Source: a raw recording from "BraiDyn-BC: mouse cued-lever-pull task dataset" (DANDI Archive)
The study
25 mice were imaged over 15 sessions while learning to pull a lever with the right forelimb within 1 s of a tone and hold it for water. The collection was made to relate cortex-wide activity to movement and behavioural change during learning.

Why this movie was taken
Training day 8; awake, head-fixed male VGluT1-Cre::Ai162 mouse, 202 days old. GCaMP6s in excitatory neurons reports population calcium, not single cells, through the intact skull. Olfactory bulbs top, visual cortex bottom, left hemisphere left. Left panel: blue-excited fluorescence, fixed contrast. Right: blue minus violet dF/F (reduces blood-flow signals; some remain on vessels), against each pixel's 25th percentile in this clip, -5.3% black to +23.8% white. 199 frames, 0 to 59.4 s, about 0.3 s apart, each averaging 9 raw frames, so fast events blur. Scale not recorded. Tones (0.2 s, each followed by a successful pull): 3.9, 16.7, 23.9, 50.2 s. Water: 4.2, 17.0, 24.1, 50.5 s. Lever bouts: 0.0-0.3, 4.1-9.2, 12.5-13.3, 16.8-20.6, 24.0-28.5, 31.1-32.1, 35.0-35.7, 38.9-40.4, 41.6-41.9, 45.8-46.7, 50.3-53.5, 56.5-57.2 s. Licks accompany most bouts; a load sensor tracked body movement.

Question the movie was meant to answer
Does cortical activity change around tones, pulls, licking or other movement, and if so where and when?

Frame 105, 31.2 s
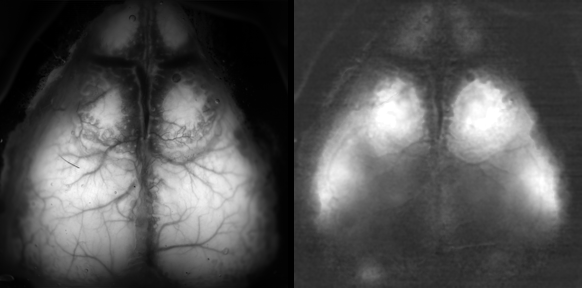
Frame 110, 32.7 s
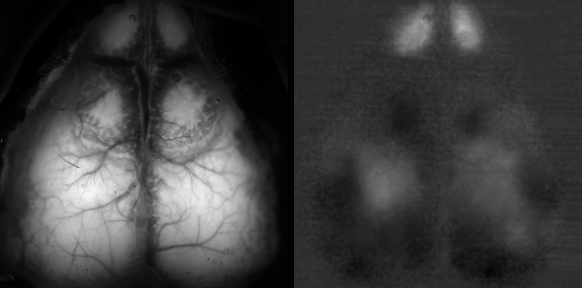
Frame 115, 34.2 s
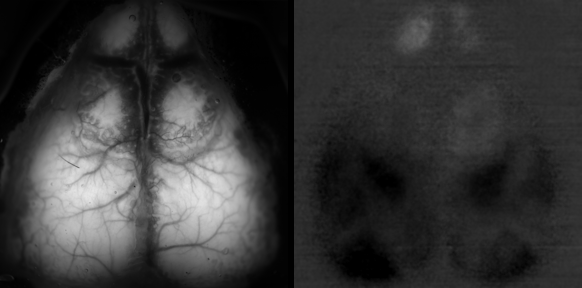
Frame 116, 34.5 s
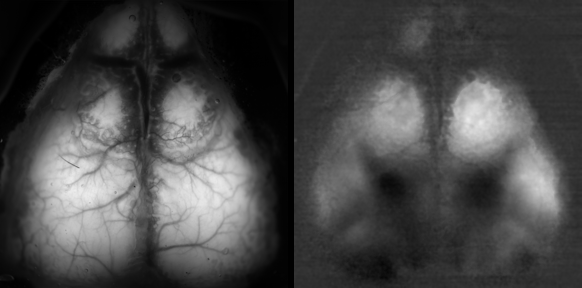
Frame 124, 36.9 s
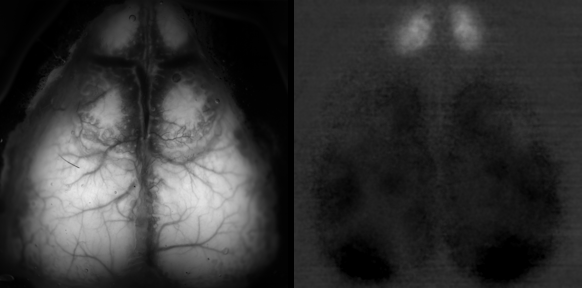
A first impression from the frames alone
Frontal and face cortex fire while the limb cores stay below baseline, before the lever moves. In the 34.5 s frame medial frontal cortex and both lateral zones are strongly active, yet each limb core is a compact dark area. The lever bout starts at 35.0 s and lick contacts at 35.1 s, so feedback from the pull cannot be the cause. One frame therefore holds opposite states in adjoining, reciprocally connected areas, which a general arousal or blood-volume change explains poorly. At 24.0 s a faint left limb core also stays darker than its raised surround, and at 50.1 s a dark oblique band remains through left limb cortex while frontal cortex rises. Inference: limb cortex may be held down or still recovering while a whisking, facial or preparatory circuit is driven. It may simply lack input until the paw moves.

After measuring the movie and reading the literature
Face-related cortex lights up while limb cortex stays dim
Once in 76 lever pulls examined, a mouse's frontal and face areas lit up about half a second before the pull while its limb areas were still below baseline, but the limb areas were climbing out of an earlier brain-wide dip, so nothing shows they were being held down.

For about half a second this mouse's cortex held opposite states. At 34.5-34.8 s frontal cortex was 13-18 % and the face zones 7-19 % above baseline, while both limb cores lay 1-3.5 % below it. The image did not move, repeat or saturate there.

It is rare. Across five awake movies, 1 of 76 lever onsets had frontal/face activity high and limb cortex below baseline in the frame before the lever, and it is this one. The same combination without a nearby pull appears in one other movie, the same mouse at rest. So this is not a regular prelude to pulling.

The tests that could name a cause were not possible: face and paw video, unaveraged frames and true violet. What can be seen is direction. After the preceding bout the whole cortex sank, frontal and face areas included. Blue fluorescence shows the limb core climbing from -6.1 % at 33.6 s, through the burst, to +5.5 % at 35.4 s. Frontal cortex began to climb in the same frames and then jumped. Limb cortex lagged; it was not driven down. It is also not a purely passive tail, since low limb signal rises faster during frontal/face activity than in quiet frames, through shared drive or scattered light.

I read this as two separable movement maps. Limb signal follows the load sensor in 5 of 5 awake movies, beyond what frontal/face activity explains; the reverse is weak. That limb rises less when no lever onset is near holds in 3 of 5 movies and fails in 2. The load bin at 34-36 s is not low, so stillness at 34.5 s is unproven. Facial movement is inference.

Suppression keeps a small chance from the rest movie, where limb falls as frontal/face rises. Those falls are mostly faster than the only two matched falls in that movie, but the other four movies show falls as fast or faster with no frontal/face rise.

Processing could exaggerate the picture but not create it. Black clipping hides the trough, the 25th-percentile baseline defines 'below', nine-frame averaging leaves one wholly pre-lever frame and blurs order, and subtraction may darken limb by about 2 %. Blue alone still shows the contrast.

The source passages read do not describe it; Fig. 7 plots task-related activity. Nearest is PMC10645427, where nearly half of striatal spike-triggered maps are active except limb and trunk cortex. What remains new is one pre-pull example.

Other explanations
1. Active suppression of limb cortex by a face or preparatory circuit. For: compact dark cores; in the rest movie limb falls while frontal/face rises (2.4 s, 4.0 to -0.2 %; 27.9 s, 4.0 to 0.8 %), and there those two-frame falls (-1.6 to -4.2 %, apart from one of -0.2) are mostly faster than the only two matched falls without a rise (-0.5, -3.1 %). Against: limb rises at 34.5 s; low limb fell during frontal/face activity in 2 of 29 steps over five awake movies; matched falls without any frontal/face rise in the other four are as fast or faster (-2.8 to -9.3 %, n=36). About 0.08.
2. Haemodynamic or subtraction residue. For: violet proxy is +2 % in limb, which deepens the corrected value by a similar amount relative to its median. Against: blue alone shows limb at -3.0 / -1.0 % with frontal R +16 %. About 0.05 as main cause.
3. Ordinary pull preparation or paw/mouth movement below sensor threshold. For: lever follows in 0.2-0.5 s. Against: 1 of 76 onsets shows it, so it is not a regular prelude; the similar map at 55.5 s (r 0.87, weak) has no lever until 56.5 s. But 31.2 s, a lever event, matches equally (r 0.89), so map shape cannot decide. About 0.2.
4. Motion, repeats or saturation: rejected.

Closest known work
PMC10645427 (opened, passages), nearest: cortical maps triggered on striatal spikes; 47.7 % show global activation except limb and trunk somatosensory regions, 28.8 % only body regions. Same: limb/body cortex excluded from otherwise active cortex. Differs: triggered on spikes, not movement; its facial-nerve map is PTA/RSP/M2. Left as new: one pre-pull example in this dataset.
PMC9671502 (opened, passages): self-initiated lever pulls; motor cortex inhibited from about 5 s before rewarded pulls; limb cortex most informative. Same: pre-pull dip. Differs: averaged over seconds, no frontal-up/limb-down frame described in passages read.
PMC8285666 (opened, passages): whisker cue excites frontal cortex and suppresses orofacial cortex, causally tested. Differs: cue-driven, orofacial not limb.
PMC12871110 (opened, passages): cortical motifs before spontaneous forepaw movement.
PMC7332290 (opened, passages): licking task imaging; nothing matching in passages read.
PMC5196025 (abstract only): whisker motor cortex at whisking initiation.
PMC6768091: not in the collection.

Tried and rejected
Motion, repeats, saturation. Violet dip by proxy. Over-representation of frontal/face-high with limb-low frames: they are rarer than independence predicts (3, 0, 6, 0, 2 against 17.6 per movie), because areas mostly rise together. Regular pre-pull pattern: 1 of 76. Limb ratio rule for lever versus no lever: 3 of 5 movies. Quiet-frame contrast SD (4.7 %) was contaminated by limb-active frames and is not used as noise. ROIs are hand placed, not atlas registered; the same-mouse ROIs were shifted by image registration.

